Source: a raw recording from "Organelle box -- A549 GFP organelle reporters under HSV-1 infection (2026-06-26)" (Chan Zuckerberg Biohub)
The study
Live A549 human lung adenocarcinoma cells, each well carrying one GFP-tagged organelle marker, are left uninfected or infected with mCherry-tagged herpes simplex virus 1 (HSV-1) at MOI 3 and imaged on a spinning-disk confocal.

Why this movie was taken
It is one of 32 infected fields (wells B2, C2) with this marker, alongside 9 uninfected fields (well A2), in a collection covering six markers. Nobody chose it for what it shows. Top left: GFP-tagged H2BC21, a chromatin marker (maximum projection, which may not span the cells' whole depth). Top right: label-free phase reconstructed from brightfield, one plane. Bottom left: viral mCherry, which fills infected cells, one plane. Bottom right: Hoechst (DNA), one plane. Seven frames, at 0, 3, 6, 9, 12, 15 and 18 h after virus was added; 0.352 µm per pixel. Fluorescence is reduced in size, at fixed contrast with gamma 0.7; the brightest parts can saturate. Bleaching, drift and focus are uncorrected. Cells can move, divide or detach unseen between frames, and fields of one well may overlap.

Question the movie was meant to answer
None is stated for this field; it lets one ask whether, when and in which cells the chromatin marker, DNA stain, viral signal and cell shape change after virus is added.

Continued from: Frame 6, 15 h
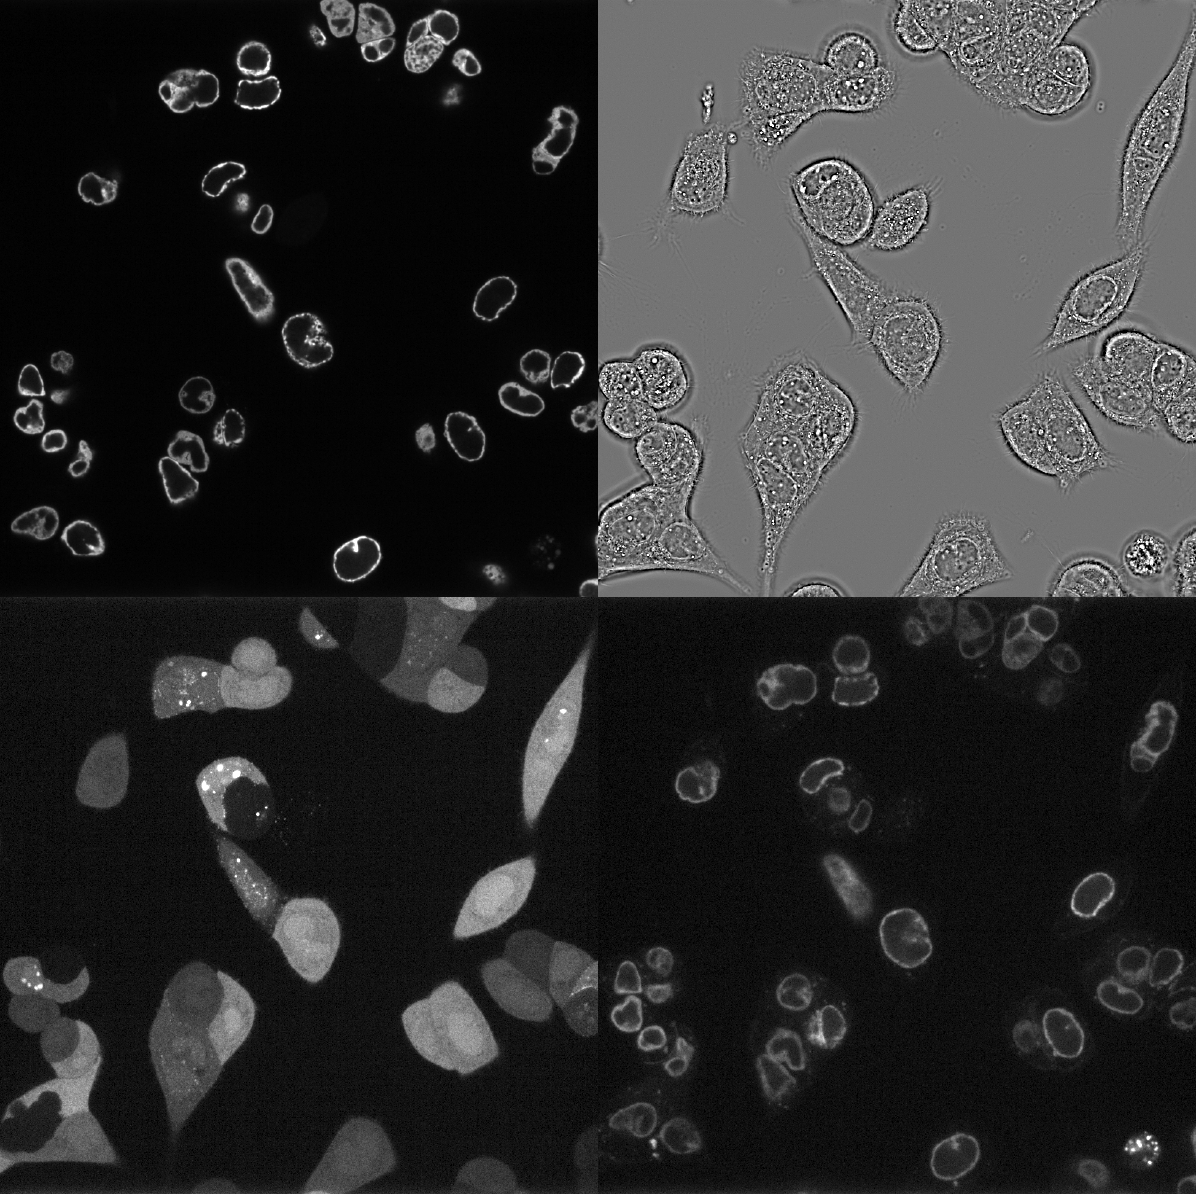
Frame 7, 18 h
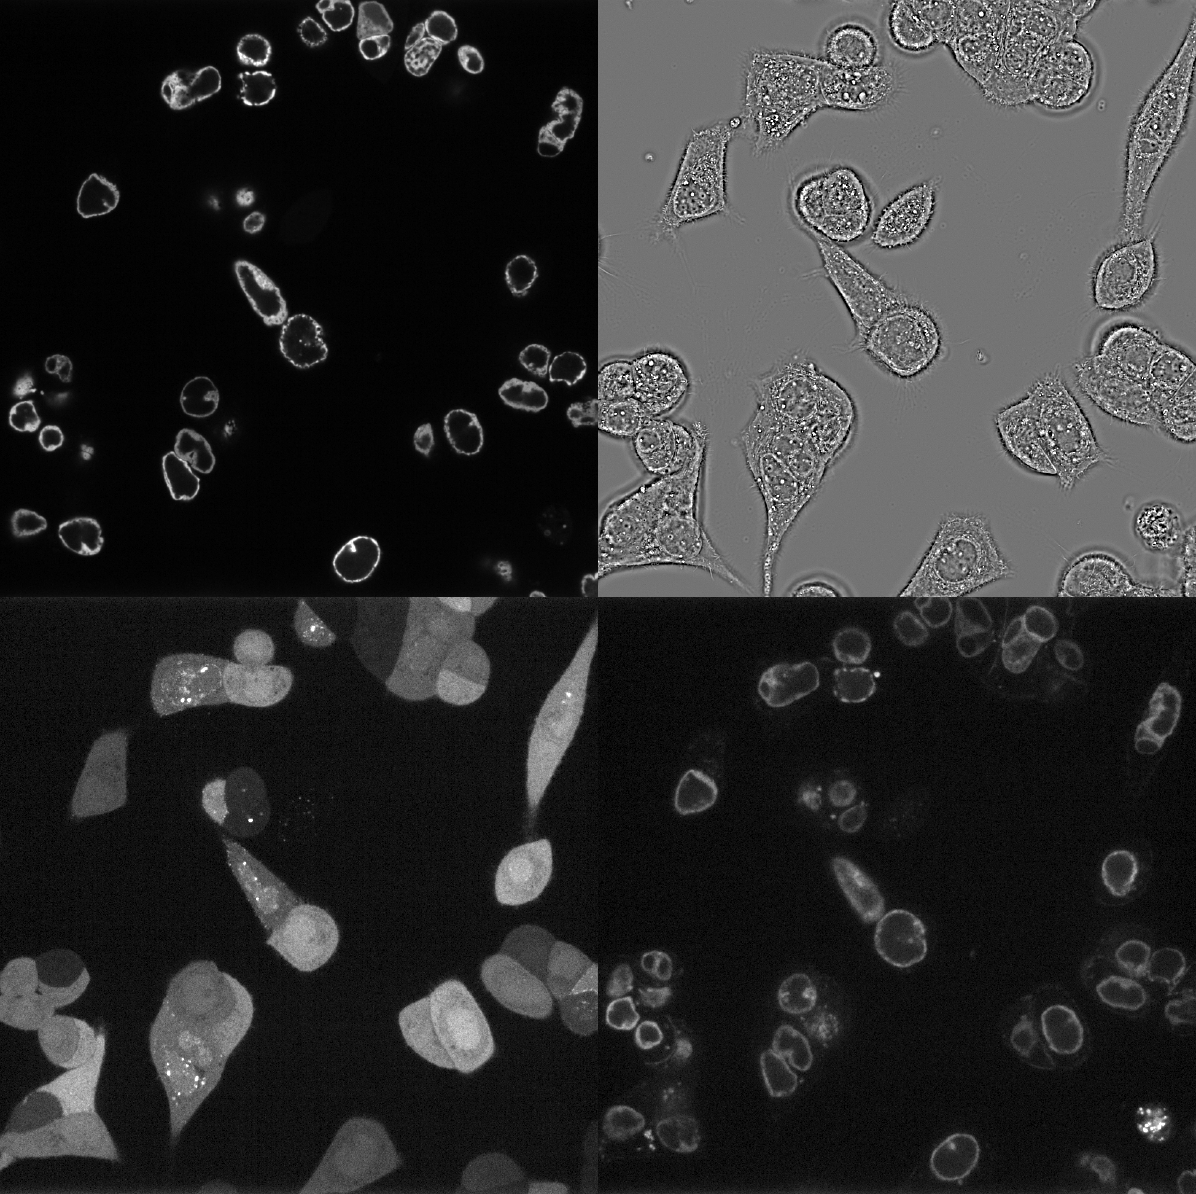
Infection has now reached nearly every remaining holdout, and more heavily infected cells are losing their nuclei. The lower-left cell that had at most a trace of mCherry now has weak signal and a smaller, marginalized nucleus. The dim upper-left cell keeps its thin chromatin rim with one spur, so its compartment is stable at low reporter level.

In the foci-bearing cell, the curved H2B shell has gone, leaving small Hoechst-positive remnants as its mCherry area shrinks to a wedge. The strong expresser in the lower-central cluster has likewise lost its shell and mCherry-bright nucleus, while Hoechst there is diffuse and speckled. A third cell, in the crowded lower-left group, has gone from a two-lobed nucleus to a small H2B clump in a Hoechst smear. H2B area falls several-fold in these cells within one interval. Because H2B is a projection, nuclear collapse, probably with cell death, is likelier than a focus shift alone, although the cells remain attached. Other late cells keep beaded rims; the central and right-hand spindle cells round up.

The body beside the foci-bearing cell now shows weak mCherry and two small nuclei, both hollow in Hoechst, so it is more likely a living, micronucleated cell than engulfed remains.

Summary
HSV-1 expresses and copies its genome in the host nucleus, and H2B shows how much chromatin it displaces. At 0 h the A549 cells are spread, with mottled chromatin filling their nuclei. By 3 h many have retracted, and a few nuclei contain large chromatin-free cavities, most of them probably early replication compartments, though at least one did not persist. By 6 h about ten cells express mCherry, most with marginalized H2B and Hoechst. About twice as many express it at 9 h, consistent with staggered onset of the original infection. At 12 h separate cavities become single compartments in some nuclei, probably by merging, while the first expresser has already lost its nucleus and another strong expresser's has shrunk by more than half. By 15 h rims are thin and beaded, mCherry is nuclear-enriched in several cells, and slow cells open their nuclei, through delayed infection or spread from neighbours. At 18 h almost every cell is affected, and three more cells have lost their chromatin shells, probably through nuclear collapse. Most cells remain attached; rounding was reversible in at least two.

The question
Largely answered. Chromatin, DNA stain, viral signal and shape all change, and infection is the likely cause. In three uninfected A2 fields cells keep spreading and dividing, mCherry stays at background, and at most one nucleus per frame looks hollow; here cell-covered area falls from about 67% to 57% by 3 h and 46% by 18 h, most nuclei become hollow, and no ordinary mitotic figure is seen. Early retraction recurs in another infected B2 field. A difference in how virus was added is not excluded. The 6 and 9 h frames show most clearly which cells change: mCherry-positive cells usually have hollow nuclei, while mottled nuclei mostly lack signal. Cavities at 3 h, and a lower-left nucleus that opened at 15 h with only a trace of mCherry, suggest that nuclear change can precede the reporter, but three-hour gaps leave the order uncertain. Shape is the weakest single-cell readout: retraction precedes most signal, and rounding also occurs in cells with filled nuclei.

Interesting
1. The granular spindle cell beside the foci-bearing cell shows no nucleus in H2B or Hoechst in any frame from 0 to 18 h, only faint diffuse GFP-channel signal, so the lack predates infection. It stays attached without diffuse mCherry, gaining only sparse puncta. It may be an anucleate fragment unable to support viral transcription (moderate confidence; its origin is unseen). Z-stacks, lamin staining and infection of deliberately enucleated cells would test this.

2. The first expresser loses its nucleus between 9 and 12 h, yet its cytoplasm stays attached and mCherry-bright to 18 h. Nuclear collapse may precede detachment by many hours, or the reporter may simply be stable (moderate confidence). Lamin and membrane-integrity markers, imaged more often, would separate these. Some cells also accumulate bright mCherry foci of unknown identity; capsid and LAMP1 co-staining could identify them.

3. Reporter level and chromatin displacement are not proportional: the isolated upper-left cell and the bottom-central cell stay relatively dim yet have thin rims. Displacement may need only modest late expression, or mCherry may report poorly on replication (moderate confidence). ICP8 staining, EdU labelling and a polymerase inhibitor, imaged more often, could test this.

